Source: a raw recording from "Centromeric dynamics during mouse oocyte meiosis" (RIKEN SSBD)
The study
A collection of confocal time-lapses of mouse oocytes in meiosis, concerning SUMO, PIAS ligases, Sgo2 and PP2A at centromeres, and centromeric cohesion.

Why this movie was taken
It is one of several recordings of oocytes expressing mNeonGreen-CENP-C, from Sgo2-/- and Sgo2+/+ genotypes, apparently for comparison; this one is Sgo2-/-. Nobody chose it for what it shows, so it may be uneventful. Left panel: fluorescence, a maximum projection of 21 planes 1.2 µm apart, so depth is lost and objects at different heights can overlap. Green is mNeonGreen-CENP-C, which targets kinetochores; magenta is not named for this set and is probably H2B-mCherry (chromosomes). Right panel: transmitted light, middle plane only. The field is 30 µm wide per panel; 398 frames, about 1.81 min apart, from 0 to 716.7 min. The meiotic stage at the first frame is not recorded, and no treatment is stated. Jumps of the whole field are probably the microscope re-centring on the chromosomes. Images are smoothed, gamma 0.8, with one fixed contrast per channel; bleaching is uncorrected, so slow dimming may not be biological.
Question the movie was meant to answer (inferred): how do chromosomes and their kinetochores behave over time in a meiotic oocyte without Sgo2?

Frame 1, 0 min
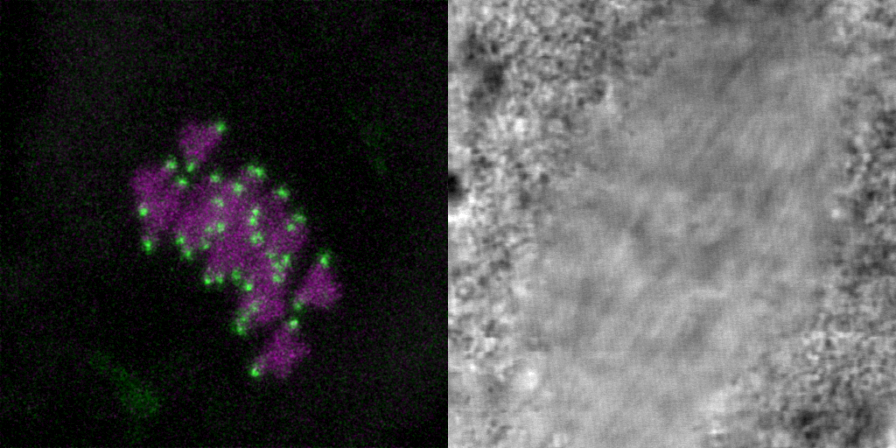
The cell is a mouse oocyte in which spindle microtubules pull on homologous chromosomes through their kinetochores. In meiosis I the homologues stay paired as bivalents, held by crossovers and by cohesin along their arms, and the two sister kinetochores of each homologue act as one unit facing one pole. Known work shows that at anaphase I separase cleaves arm cohesin, while Sgo2 and its partner PP2A protect Rec8 cohesin at centromeres, keeping sisters joined until meiosis II. Without Sgo2, sister cohesion should fail once separase acts, leaving single chromatids. Anaphase I itself may also be affected: published Sgo2-deficient oocytes silence the spindle checkpoint poorly, extruding polar bodies about 2 h late and in only 61% of cells against 88% of controls (PMC3816256). Both are predictions to test here.

At present the oocyte appears to be in late prometaphase or metaphase I. The chromosomes form a broad plate across a smooth, organelle-poor zone in transmitted light, which is the spindle region. CENP-C foci lie on both sides of the plate, and the more isolated chromosomes at its edges carry foci at opposite ends with chromatin bulging outward, as expected of bioriented bivalents under tension. Some foci look double, probably sister kinetochores side by side. I count very roughly the 40 expected from 20 bivalents, though overlap in the projection prevents certainty. Cohesion therefore seems intact so far, as expected before separase acts.

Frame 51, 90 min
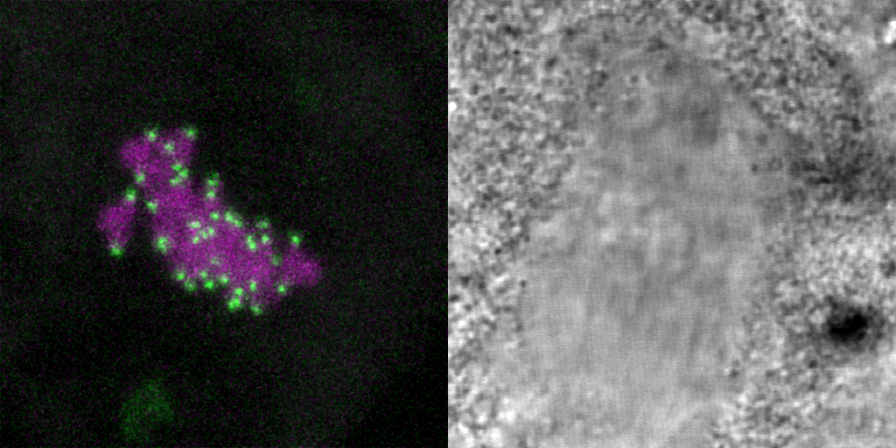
The oocyte is still in meiosis I, finishing chromosome alignment rather than entering anaphase. One bivalent came away from the plate toward a pole from about 7 min, stood clear or beside a neighbour until about 50 min with CENP-C foci at both ends along the spindle axis, and had rejoined by 56-60 min. From about 45 to 67 min a second bivalent, at one end of the plate, was drawn out toward the same pole and then returned. Probably the pulls on their two homologues were briefly unbalanced, then evened out as microtubule attachments were adjusted. This makes late prometaphase likelier at the start, and by 76-90 min most bivalents sit in a tighter plate.

The plate and bivalent axes rock together, by roughly 15° one way by 43 min and 25-30° back by 90 min, so the whole spindle is probably turning. Weak, diffuse patches of CENP-C-channel signal lie beyond opposite faces of the plate and turn with it; they probably sit near the poles, though what they contain is unknown.

No homologues or single chromatids have visibly separated. Edge bivalents still stretch between opposed kinetochores, so the linkage between homologues withstands tension without Sgo2, as expected before separase acts.

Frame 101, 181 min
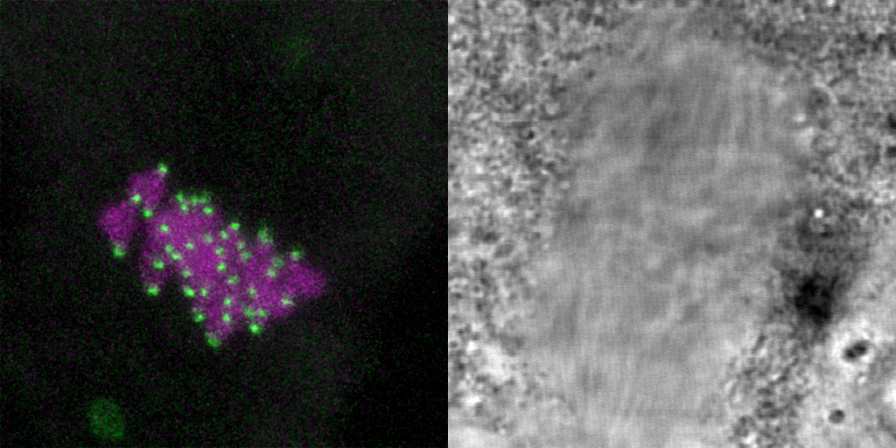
The oocyte holds its bivalents in a metaphase I-like plate throughout these 91 minutes, and no homologues have visibly separated. Holding this long is normal in mouse oocytes, where meiosis I takes many hours. Separase is probably still restrained by securin and cyclin B-CDK1, so no cohesin is being cut and any lack of protection by Sgo2 would not yet show.

The plate is active rather than static. Bivalents at its ends stretched out along the spindle axis around 103 min and were drawn back within about 10 min; another protruded near 128 min, the plate was most compact around 139-152 min, and two bivalents stand slightly apart again at 181 min. Each still carries CENP-C foci at opposite ends, so these are probably small shifts in force balance on bioriented pairs.

Fine fibres, probably bundled microtubules, cross the organelle-poor zone roughly perpendicular to the plate, as they did in the first hour. The diffuse CENP-C-channel patches lie on that axis, about 28 µm apart, which strengthens the idea that they sit near the poles. The patches and plate turn by only about 15°, so the spindle largely holds its orientation over this interval.

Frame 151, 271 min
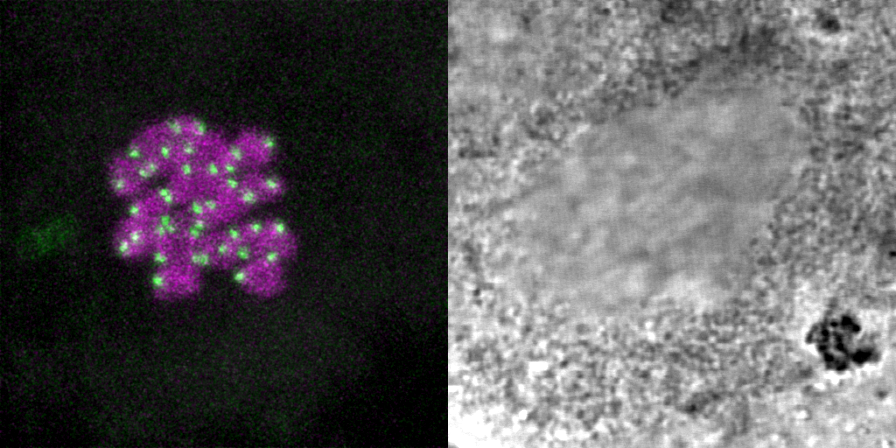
The oocyte is still in meiosis I: its bivalents hold together while the spindle swings to a new orientation. The axis from plate to polar patch turns by roughly 50°, steadily rather than in one jump, and the bivalents' long axes turn with it. By 271 min the spindle is probably also tilting toward the viewing direction. The brighter patch draws in from about 14 to 11 µm from the plate centre in projection, the other fades from view, the organelle-poor zone shortens and loses its clear fibres, and the plate looks rounder, with kinetochores spread over its face. For a half-length near 14 µm this would be a tilt of about 40°, though true shortening of the spindle could contribute. In other mouse oocytes, actin-driven forces move and turn the spindle; which force acts here is unknown.

Around 188-226 min a bivalent at the plate's edge stretched toward one pole, its leading CENP-C focus in front, yet it remained with the group. By 271 min gaps separate neighbouring bivalents, but no homologue sets move apart, so the looser look is not anaphase. Separase probably remains inactive, leaving the need for Sgo2 untested.

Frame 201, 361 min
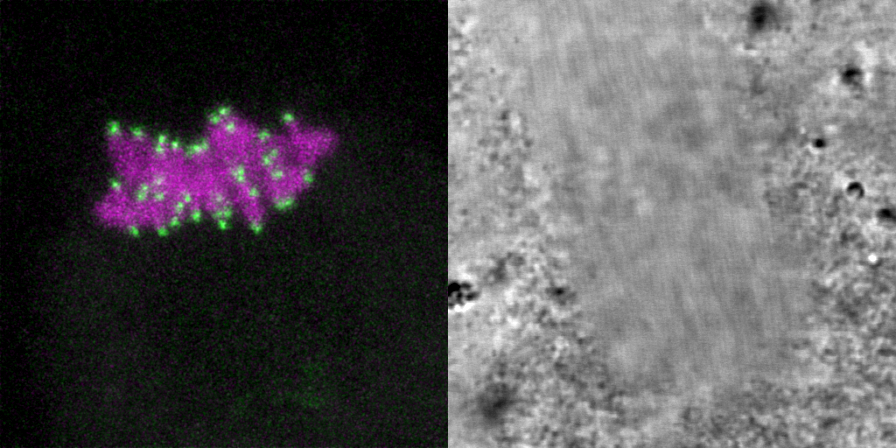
The oocyte keeps its bivalents together while the meiosis I spindle reorients through depth and comes back side-on. By 301-316 min the spindle is strongly tilted toward the viewer, with a nearly round organelle-poor zone, the visible polar patch only about 10 µm from the plate centre, and bivalents spread out so that many can be told apart. Most of these still carry two CENP-C foci at opposite ends, which argues that crossovers and arm cohesion hold the homologues together.

Meanwhile, the bivalent axes and the visible polar patch turn together by roughly 65-70°. By 361 min long fibres again cross a tight plate with kinetochores on both faces. A patch about 15 µm from the plate implies a length near the earlier 28 µm if the spindle is symmetric, so tilt probably explains the shortening suspected at 271 min.

Paired foci look farther apart as the spindle flattens, mainly from reduced foreshortening, though added tension is possible. No homologue sets or single chromatids separate, so the need for Sgo2 remains untested.

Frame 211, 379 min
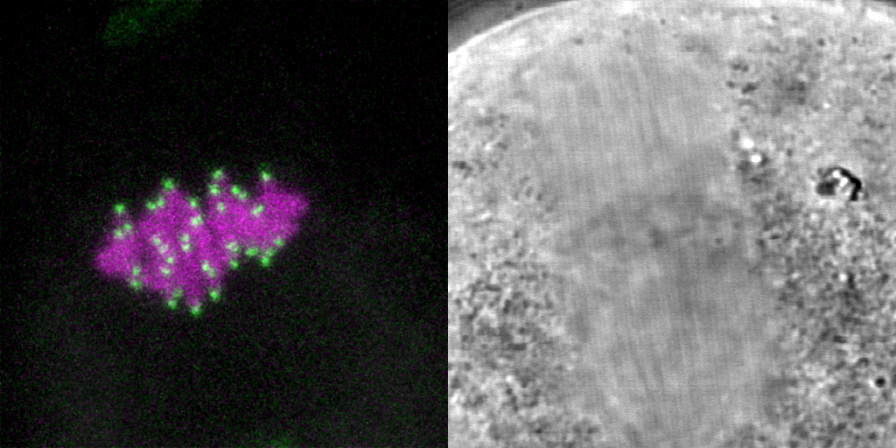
The oocyte now has one spindle pole beside its surface, the position needed to divide off a small polar body. The cell edge comes into view at 374 min, and by 379 min a CENP-C-channel patch lies within a few micrometres of it, with microtubule fibres running from that side through the plate. The spindle may have been there earlier, because drift of the chromosomes within the field also helped expose this region. Both patches are visible at 379 min, about 29 µm apart with the plate near the middle, which supports the symmetric, unshortened spindle assumed at 361 min.

At 365-366 min, bivalents at both ends of the plate project toward the cortical pole, CENP-C foci leading. They fall back into line by 370-379 min, probably as opposing pulls rebalance. This return argues against anaphase: the links between homologues still hold, so separase is probably inactive and the need for Sgo2 remains untested.

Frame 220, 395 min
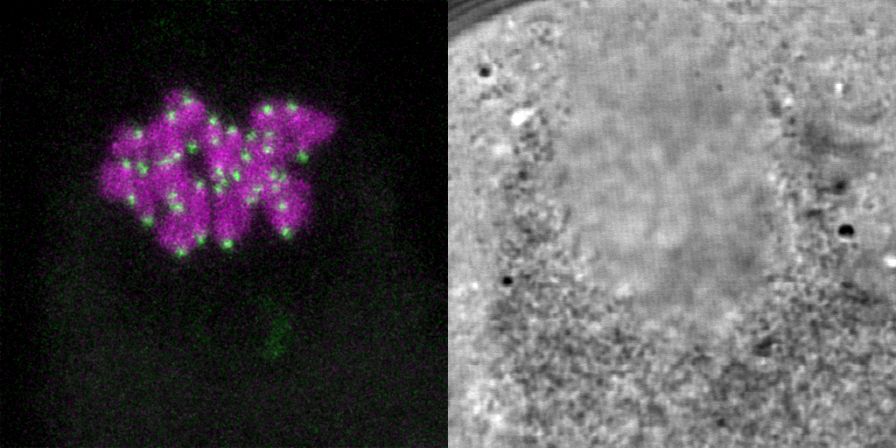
The oocyte is still in meiosis I, and its spindle is probably tipping toward the viewing direction again, as it did around 301-316 min. The polar patches draw together from about 29 to roughly 22 µm in projection, the cortical one fades, and the microtubule fibres disappear from the transmitted-light plane. Over the same minutes the plate broadens, kinetochores spread over its face, and gaps open between bivalents. A tilt of about 40° would explain all of this, although some true spindle shortening cannot be ruled out. So the side-on, cortex-facing posture at 379 min was not yet a settled one.

The bivalent at one end of the plate stretches toward the cortical pole at 390 min, a CENP-C focus leading, and is drawn back by 394 min, so its homologues probably remain linked.

The gaps could suggest anaphase onset, but many foci stay mid-group and no two chromosome sets part. The need for Sgo2 remains untested.

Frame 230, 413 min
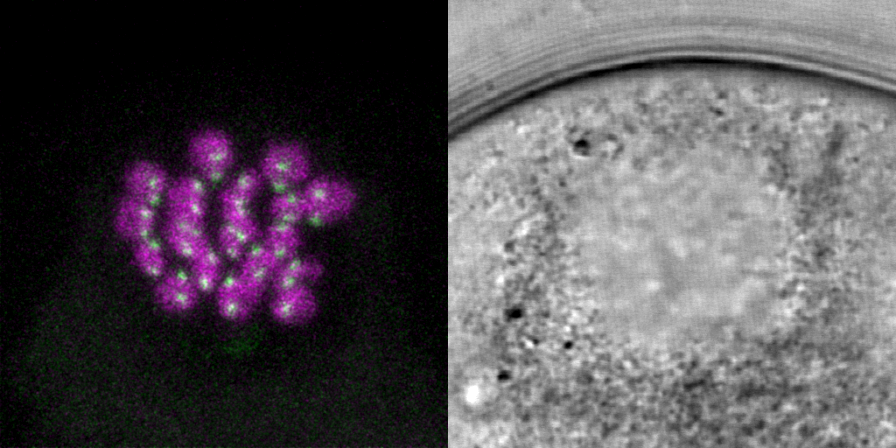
The oocyte is still in meiosis I, its spindle turning further end-on so that the metaphase plate is now seen nearly face-on. The visible polar patch falls from roughly 12 to 8 µm from the plate centre in projection. For a half-length near 14.5 µm, that means a tilt growing from about 35° to 55-60°, and the organelle-poor zone rounds up accordingly.

The bivalents spread mainly between 395 and 404 min, then keep their neighbours in curved rows as the view shifts, so the assembly is probably turning as one body. Open lanes between rows may be occupied by microtubule bundles, though none is labelled.

The plate lies about 11 µm from the visible cell edge, less than around 379 min. The spindle may have shifted as it turned, although a change of focal plane could contribute.

Many bivalents still carry two CENP-C foci, now closer in projection. This fits foreshortening of linked homologues rather than anaphase, so the need for Sgo2 remains untested.

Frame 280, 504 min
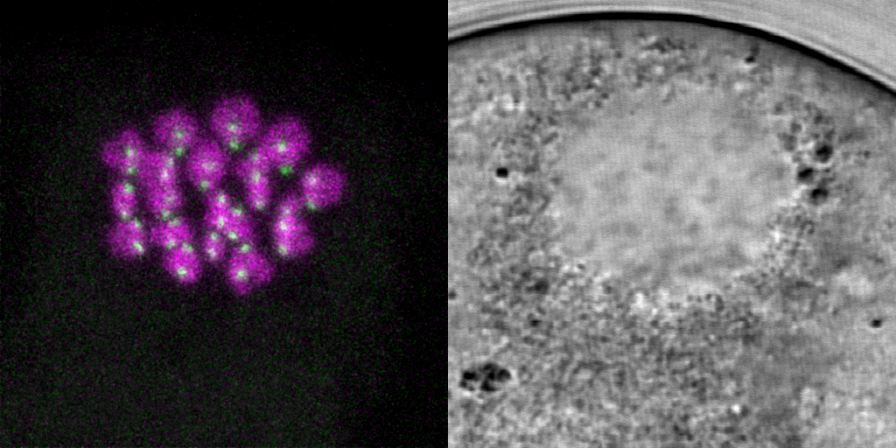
The oocyte remains in meiosis I, with its spindle viewed nearly end-on for most of these 91 minutes. The organelle-poor zone stays roughly round and the CENP-C pairs lie only about 1 µm apart in projection. A polar patch is glimpsed only faintly and briefly, near 431-435 and 487-491 min, about 7 µm from the plate centre on the side away from the visible cortex; it probably comes and goes because that pole lies at the limit of the imaged depth. By 504 min several pairs align in rows again, probably because the spindle is tilting slightly back. The spindle axis thus runs mainly through depth, not toward the visible cortex still about 11-12 µm from the plate; whether a pole nears the surface above or below cannot be seen.

This view exposes the plate's arrangement. Large bivalents ring its rim, kinetochores inward and arms bulging outward, while smaller ones occupy the middle. Kinetochore fibres probably hold centromeres within the spindle, leaving bulky arms outside.

Roughly 18-20 bodies can be distinguished, most with paired foci, and about 40 foci in all, supporting intact bivalents. Anaphase now seems late, but without the staging and control this cannot be blamed on missing Sgo2.

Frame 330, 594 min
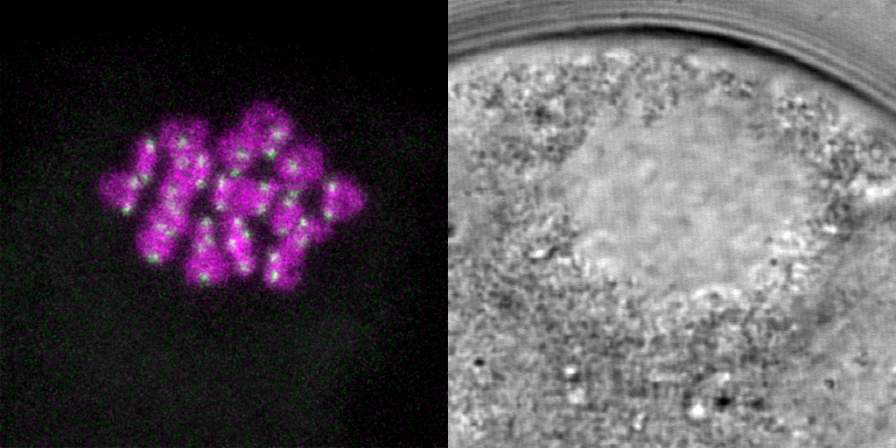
The oocyte is still in meiosis I with its homologues linked, and its spindle is perhaps tipping slightly back from the end-on view. In a slender edge bivalent and in the one at another edge, CENP-C foci move from roughly 1.3 µm apart at 504-511 min to 2-2.4 µm by 594 min, along an axis pointing toward and away from the nearby visible cortex. Large bivalents nearest that cortex hardly change, at about 1.2-1.5 µm, so the tip is modest or those few bivalents are stretching. A faint polar patch is glimpsed near 569 and 581 min, about 7.5-8.5 µm from the plate centre on the side away from the visible cortex, which fits an axis leaning that way. The lanes between bivalents partly close, but the organelle-poor zone does not lengthen along the axis, so a full return side-on has not begun. At the rim away from the cortex, a small bivalent slides across a large one, and by 590-594 min the two look like one stretched body.

No two chromosome sets form, so separase is probably still inactive. In published Sgo2-deficient oocytes, bivalents stretch more and the spindle checkpoint is poorly silenced (PMC3816256), which could prolong this stage. Without the control, imaging stress or ordinary slowness remain equally possible.

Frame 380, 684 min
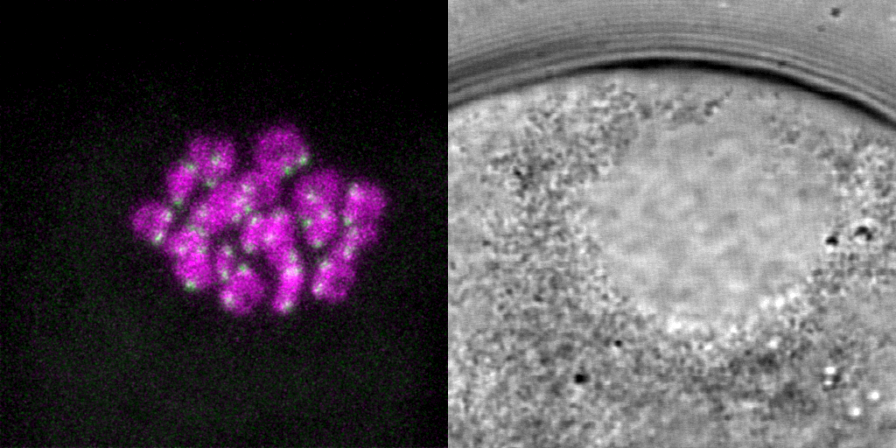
The oocyte still holds its homologues together in meiosis I, with its spindle strongly tilted. The spindle has not come back to a side-on view: the organelle-poor zone stays roughly round and lanes stay open between bivalents.

Neighbouring bivalents slide slightly past one another, revealing more of the plate. The small and large bivalents that overlapped at the rim away from the cortex come apart by 666-684 min, each keeping its own CENP-C foci. Their stretched look was therefore overlap; separated homologues are less likely, because they would be expected to move toward opposite poles.

Organelles thin out between the spindle region and the visible cortex from about 610 min, and by 650-660 min clear cytoplasm reaches almost to the surface. The plate centre lies about 10.6 µm from that surface, hardly closer than the 11 µm of 594 min. The spindle may be displacing organelles there, or cortical actin excluding them; a changed focal plane is equally possible.

After over 11 hours, ordinary slowness is less convincing and a severe delay or arrest more so. Published Sgo2-deficient oocytes often do this: only 61% extruded a polar body and 40% failed to activate APC/C-Cdc20, against 88% and 12% in controls (PMC3816256). Persistent checkpoint signalling is thus a plausible cause, but imaging stress could act too. Sister protection remains untested.

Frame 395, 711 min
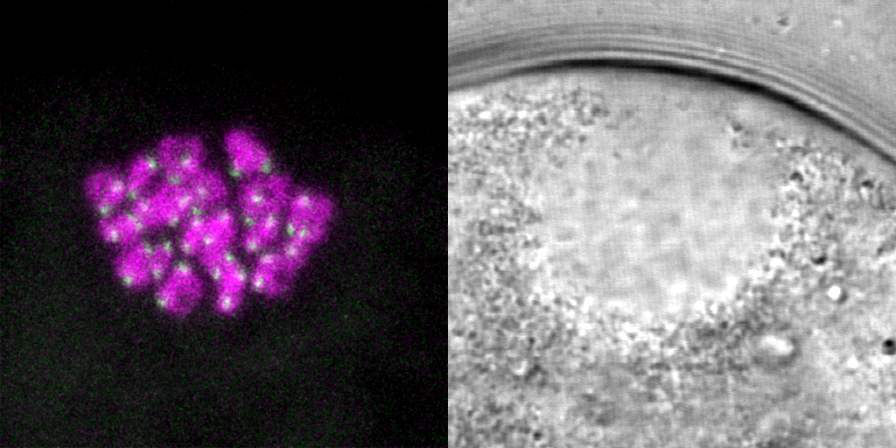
The oocyte remains in meiosis I with its homologues linked, now within minutes of the recording's end. The bivalents keep their neighbours and the lanes between them, and no two chromosome sets form, so separase is probably still inactive.

The large bivalent nearest the cortex changes gradually. Its CENP-C foci, both facing the plate interior, go from about 1.3 to just over 2 µm apart, and its chromatin narrows from round to elongated. One continuous body still spans both foci, so this is probably a turn of that bivalent or some added tension, not homologues parting. Most other pairs change less, arguing against a large tilt of the whole spindle.

The clear cytoplasm between the spindle region and the cortex persists, and is widest around 700-711 min, yet the plate is no closer, still about 10-11 µm away. The spindle is therefore not visibly moving in to divide.

With no anaphase I through 711 min, this oocyte cannot show whether sister cohesion needs Sgo2.

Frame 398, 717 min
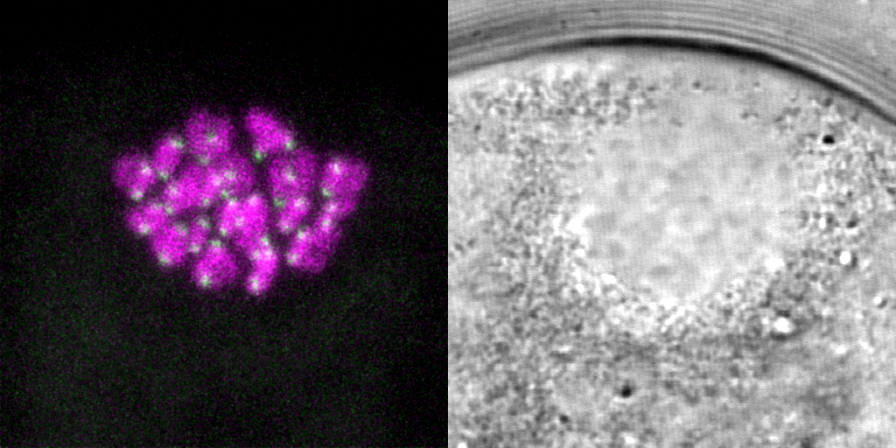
The oocyte ends the recording still in meiosis I, with its homologues apparently linked. The chromosomes shift by about 2 µm, but the cortex and organelle-poor zone move with them, so this is mainly a field shift rather than spindle migration. The bivalents keep their neighbours, and most of those that can be told apart keep paired CENP-C foci. The stretching of the bivalent nearest the cortex has paused, its foci staying about 2 µm apart. Largely clear cytoplasm still extends toward the cortex.

Over nearly 12 hours, the kinetochores held bivalents under tension, and the spindle turned repeatedly without recognisable anaphase I. The chromosome signal roughly doubled meanwhile, while CENP-C foci dimmed only slightly, so bleaching was mild and the oocyte was probably still making the chromosome reporter, although chromatin compaction could add to the rise. Separase was therefore probably never fully activated. Persistent checkpoint signalling, imaging stress or poor oocyte quality could explain this, and the movie cannot separate them or link the delay to missing Sgo2. It shows that homologue linkage can last without Sgo2; whether sister centromeres need Sgo2 once separase acts remains untested here.

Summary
In this oocyte, spindle microtubules pull on kinetochores marked by CENP-C, while crossovers and arm cohesion are expected to hold homologues together as bivalents. At 0 min the bivalents formed a broad plate, probably in late prometaphase I. Two bivalents strayed toward one pole, at about 7-50 and 45-67 min, and rejoined; by 90 min the plate was tighter. From 181 to 361 min the spindle turned by well over 90° in total, tilting through depth and returning side-on. At 379 min one pole lay within a few micrometres of the cortex, but by 395-413 min the spindle was probably tipping end-on again. It then stayed strongly tilted, with open lanes between roughly 18-20 bodies, most carrying paired CENP-C foci. From about 610 min organelles cleared between spindle and visible cortex. No anaphase I was recognised by 717 min, so separase was probably never fully activated. Arrest, severe delay or imaging stress could explain this.

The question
The movie answers partly. Without Sgo2, this oocyte's kinetochores align bivalents and sustain biorientation: edge bivalents carry CENP-C foci at opposite ends at 0 min, and the plate survives repeated spindle turning (271, 395 min). Roughly 40 foci are counted throughout, and paired foci on about 18-20 bodies at 594 and 717 min suggest that homologues remain linked. The end-on view weakens this late evidence, since separation along depth could be hidden, although two full overlapping sets should have shown more bodies.

It does not answer whether sister centromeres lose cohesion early, because no anaphase I or meiosis II is seen. Nor can the delay be attributed to genotype. Two other Sgo2-/- oocytes of the same session also stay undivided to 717 min, and published Sgo2-deficient oocytes are delayed and often fail to extrude a polar body (PMC3816256). But a Sgo2-/- oocyte of another session enters anaphase I at about 468 min, two Sgo2+/+ recordings end undivided at 437 min, and no Sgo2+/+ recording of this session is available.

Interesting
1. The spindle approached the cortex (379 min), then tipped away from that side-on posture. Its cortical anchoring may be unstable, or it may be waiting for anaphase. The reorientation is fairly certain; the cause is unknown. One Sgo2-/- oocyte of this session instead kept its spindle roughly side-on beneath the cortex for hours, so loss of Sgo2 alone need not unsettle it. Labelling actin and spindle poles in both genotypes, with actin or myosin inhibitors, would test this.

2. Diffuse CENP-C-channel patches turned with the spindle near its poles, about 28-29 µm apart when side-on, and were only glimpsed after 413 min. Patches or arcs cap both spindle poles in Sgo2-/- and Sgo2+/+ oocytes of other recordings too, so a polar position is very likely and not a mutant trait. They could be reporter at acentriolar microtubule-organising centres, which merge to form the poles of this spindle (PMC4501430), or autofluorescent material gathered there; identity is a guess. Pericentrin co-labelling and reporter-free oocytes would help.

3. Large bivalents ringed the rim, kinetochores inward and arms outward, with smaller ones central (504 min). A Sgo2+/+ oocyte shows the same arrangement, so it does not depend on losing Sgo2. Spindle fibres may exclude bulky arms. I am moderately sure of the pattern, not the mechanism. Three-dimensional tracking with chromosome-specific probes and labelled microtubules would test it.

